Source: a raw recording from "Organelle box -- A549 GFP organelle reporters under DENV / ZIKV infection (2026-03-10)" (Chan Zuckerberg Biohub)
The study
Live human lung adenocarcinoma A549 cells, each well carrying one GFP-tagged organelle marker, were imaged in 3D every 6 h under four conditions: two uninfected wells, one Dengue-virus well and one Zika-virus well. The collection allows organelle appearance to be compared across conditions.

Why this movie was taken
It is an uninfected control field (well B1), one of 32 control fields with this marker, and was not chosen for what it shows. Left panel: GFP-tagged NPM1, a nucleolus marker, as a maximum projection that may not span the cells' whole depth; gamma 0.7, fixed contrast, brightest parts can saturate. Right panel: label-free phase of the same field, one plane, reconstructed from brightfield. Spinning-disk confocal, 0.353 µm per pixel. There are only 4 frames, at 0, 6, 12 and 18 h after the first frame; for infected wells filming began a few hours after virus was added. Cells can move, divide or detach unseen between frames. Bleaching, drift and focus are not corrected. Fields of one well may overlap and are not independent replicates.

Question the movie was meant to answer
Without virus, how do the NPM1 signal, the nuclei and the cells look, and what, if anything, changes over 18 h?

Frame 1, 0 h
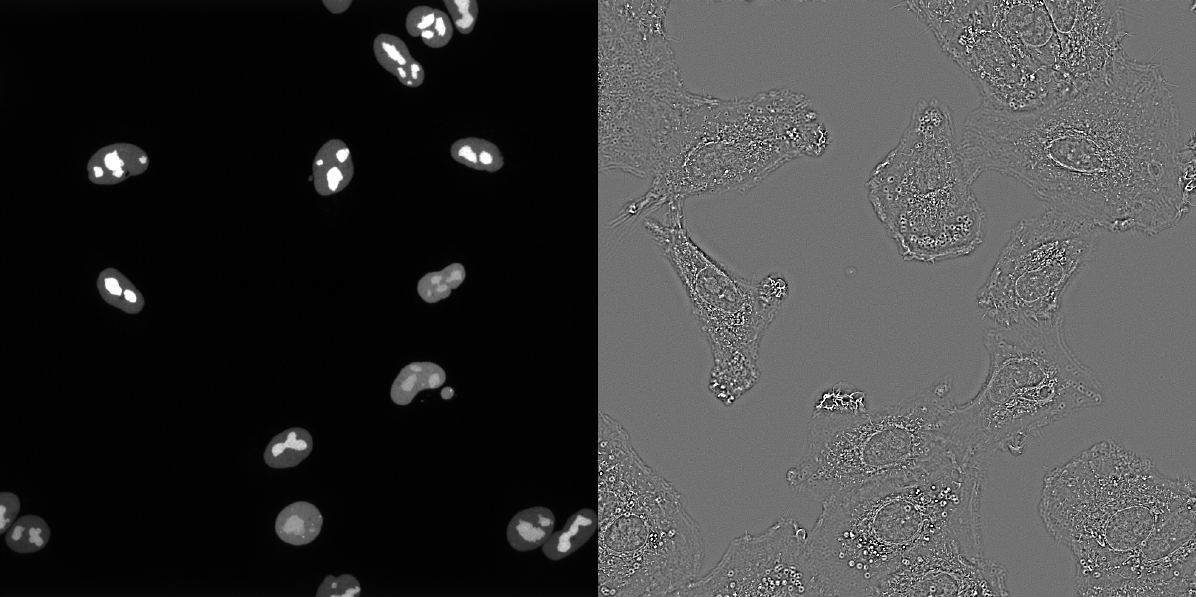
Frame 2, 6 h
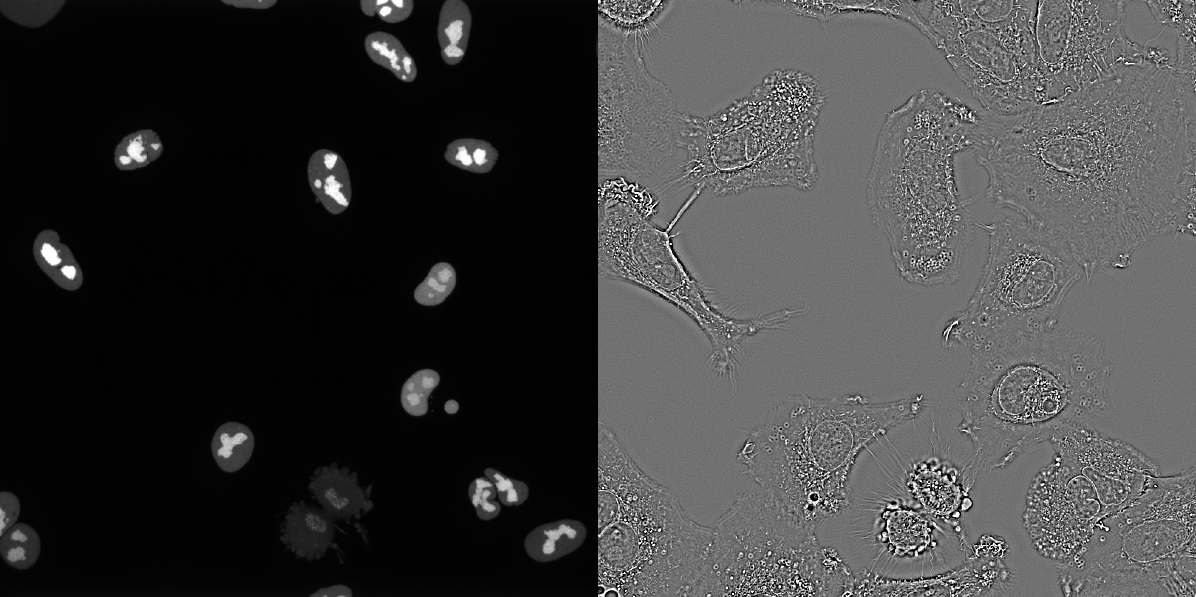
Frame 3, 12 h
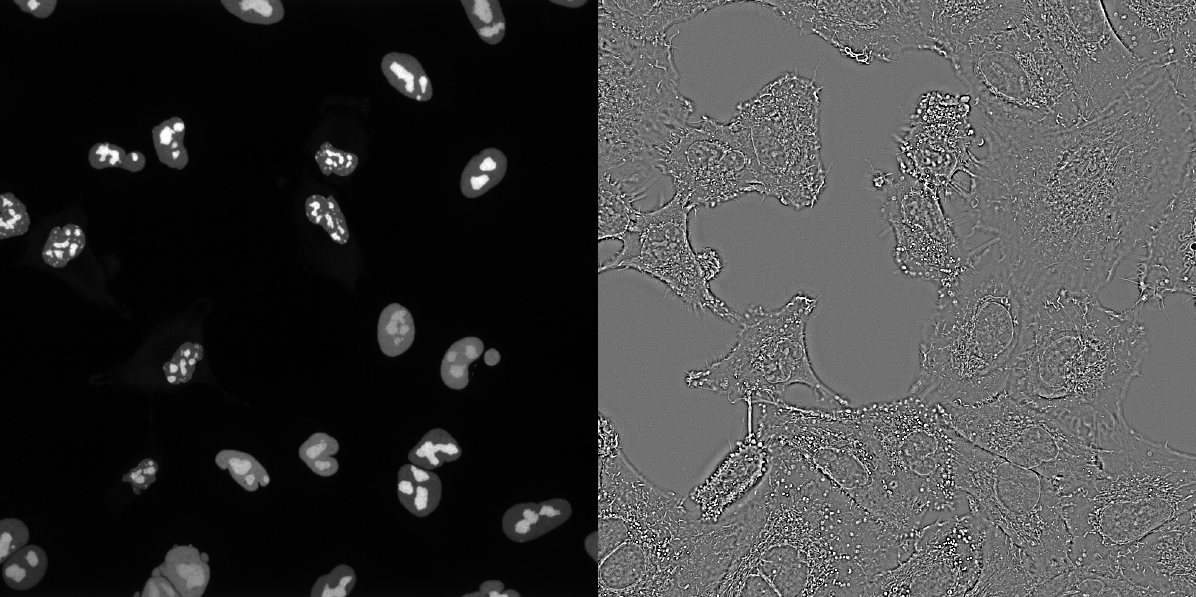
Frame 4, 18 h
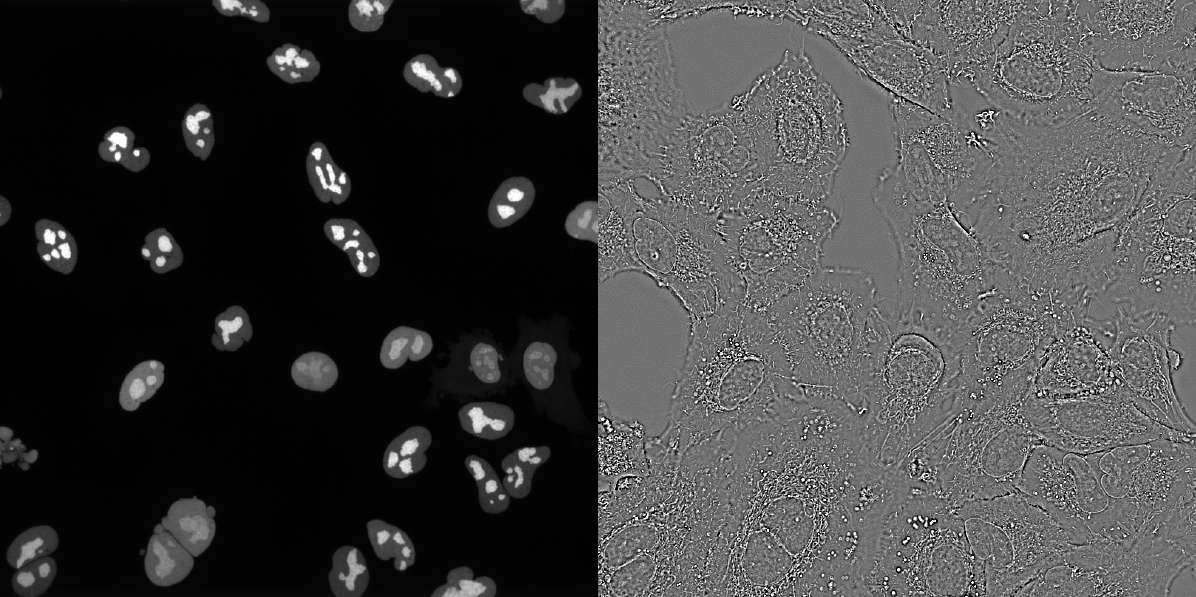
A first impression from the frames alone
A local, probably inherited state in which NPM1 partitions weakly into nucleoli. Frames: three neighbouring nuclei at 0 h have brighter nucleoplasm and dimmer nucleoli than other cells. The oval one keeps this through 12 h without dividing, and probable daughters of the other two have it too. Earlier notes put total NPM1 near that of neighbours, so the difference looks like partitioning rather than amount. Uneven illumination cannot easily brighten nucleoplasm while dimming nucleoli. Inference: the patch may be a clone with low rRNA synthesis, altered tag or oligomerisation, or different ploidy. In a polyclonal reporter line this state could be mistaken for a stress or virus effect.

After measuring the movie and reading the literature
Two stable NPM1 patterns in one reporter line
In six of six fields of this NPM1-GFP line some cells hold the tagged protein only weakly in the nucleolus; the state lasts between frames and was shared by both daughters in all eight divisions that could be scored, but its cause is untested.

What cannot be tested here comes first: no genotype, antibody stain, second nucleolar marker or line history is available, so the cause of this pattern is inferred.

What is seen is firm. NPM1 normally concentrates in nucleoli. In this uninfected field 3 of 15 nuclei at 0 h do this weakly: nucleoli only 1.75-1.9 times the nucleoplasm, against 4.2-6.4 in the other 12. Nucleoplasm is brighter; nucleoli are dimmer than in bright neighbours, though some dim high-ratio nuclei have equally dim nucleoli. The first reader was right about the contrast but not about its being a local patch: such cells occur in 6 of 6 fields, 12 of 51 non-mitotic control nuclei at 0 h.

The ratios form two groups near 1.9 and 5.0 (218 nucleus-frames, and again in 42 nuclei at 0 h alone), with a few intermediates, mainly in well A1. Both groups exist at the same mean brightness, so amount is not the cause. Saturation understates the gap. Strong blur could mimic it, but nucleolar edges are equally sharp. Projection could dim a nucleolus but not readily brighten the nucleoplasm too; raw 3D was not available.

The state lasts. Of 111 conservative links, 107 kept it (22 of 24 low); the four exceptions look like mislinks or cells near division. In 8 control sister pairs, 5 were low-low, 3 high-high and none mixed. Pairing used telophase, early-G1 haze or a tracked mother, with some judgement. A cruder automatic pairing gave 2 mixed of 9; I read both as mispairings. Neighbours resemble each other at 6, 12 and 18 h but not at 0 h, so inheritance is supported for one division and an older clone patch is not shown.

The likeliest reading is a mixed line with two forms of tagged NPM1. GFP-B23.2, lacking the C-terminal RNA-binding part, is known to occupy nucleoplasm and nucleolus (PMC3902904), and edited pools carry varied alleles (PMC11037917). What remains new is only that both patterns coexist stably in this untreated line. A real difference between nucleoli is not excluded: low cells have slightly smaller nucleolar fraction, weaker phase texture and larger nuclei. Lasting stress is less likely but also open, since stress moves NPM1 the same way (PMC5133708).

The practical message: about a quarter of untreated control cells at 0 h, and 30 of 92 nuclei at 18 h, look partly "stressed" by this marker. Since the share per control field at 0 h runs from 1/11 to 5/12, infected-versus-control averages of NPM1 contrast should be made within class or in cloned cells.

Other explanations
1. Real heritable nucleolar difference (low rRNA synthesis, composition, ploidy), about 18%. For: low cells have a smaller nucleolar fraction (0.31 vs 0.36), larger nuclei (1520 vs 1360 px), weaker relative phase texture (0.96 vs 1.07) and rounder-outlined nucleoli (solidity 0.886 vs 0.843); all small, repeated cells make p-values unreliable. Against: nucleolar number (2 vs 2) and area (339 vs 365 px) are similar, and low cells divide.
2. Lasting stress or modification, about 10%. NPM1 leaves nucleoli under stress (PMC5133708). Against: 22 of 24 low links kept the state (both exceptions explained above), and it was shared by both daughters in 8 of 8 pairs.
3. Cell-cycle stage, about 4%. Telophase, early-G1 and pre-mitotic cells do have lowered ratios (a ZIKV high lineage read 1.7 in telophase), so the 18 h main pair at 1.6/1.5 is the weakest of the 8. Early-G1 high cells with more haze already read 3.1 and 3.9. Steady interphase low cells are not explained.
4. Expression saturating nucleolar sites, about 2%: both classes exist at matched brightness; low-class ratio rises with brightness (Spearman 0.49).
5. Optics, saturation or projection, about 1%.
6. Cytoplasmic (AML-type) mutant as the tagged form: unlikely; no interphase cytoplasmic excess was seen.

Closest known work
Nearest: PMC3902904 (opened at passages): GFP-B23.1 mainly nucleolar, B23.2 in nucleoplasm and nucleolus, B23.3 nucleolar but clearly nucleoplasmic. Same two patterns; differs in being deliberate transient transfection in HeLa. Left as new: both patterns coexisting, stable and shared by sisters, in this untreated A549 line.
PMC11037917 (opened at passages): edited populations hold tagged, mutated-tag, indel and wild-type alleles, clonal isolation advised. Same proposed cause; not about NPM1.
PMC5383266 (opened at passages): C-terminal NPM1 mutants' location depends on wild-type NPM1; those are cytoplasmic to nucleolar, here nuclear.
PMC5133708 (opened at passages): acute stress moves NPM1 to nucleoplasm; here no treatment and lasting.
PMC11098740 (opened at passages): localisation as clone barcode in intron-tagged pools; no two-class NPM1 line in the passages read.
PMC5707013 (abstract only): R2 variant lacks the nucleolar localisation domain.

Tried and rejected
Rejected: saturation, defocus, brightness and virus as causes; a unique patch (all six fields; main field 0 h p=0.17). Unresolved: phase structure of nucleoli, one plane, small differences. Automatic haze pairing is a poor sister test: of 9 pairs 7 were concordant and 2 mixed, and some concordant pairs were not true sisters (two distant main cells; ZIKV cells lit by a neighbour's haze), so it was used only to find candidates. Low ratio in mitosis or early G1 is not the state, so hazy cells were left out of the pooled fit. Infected fields were not used for the sister count.

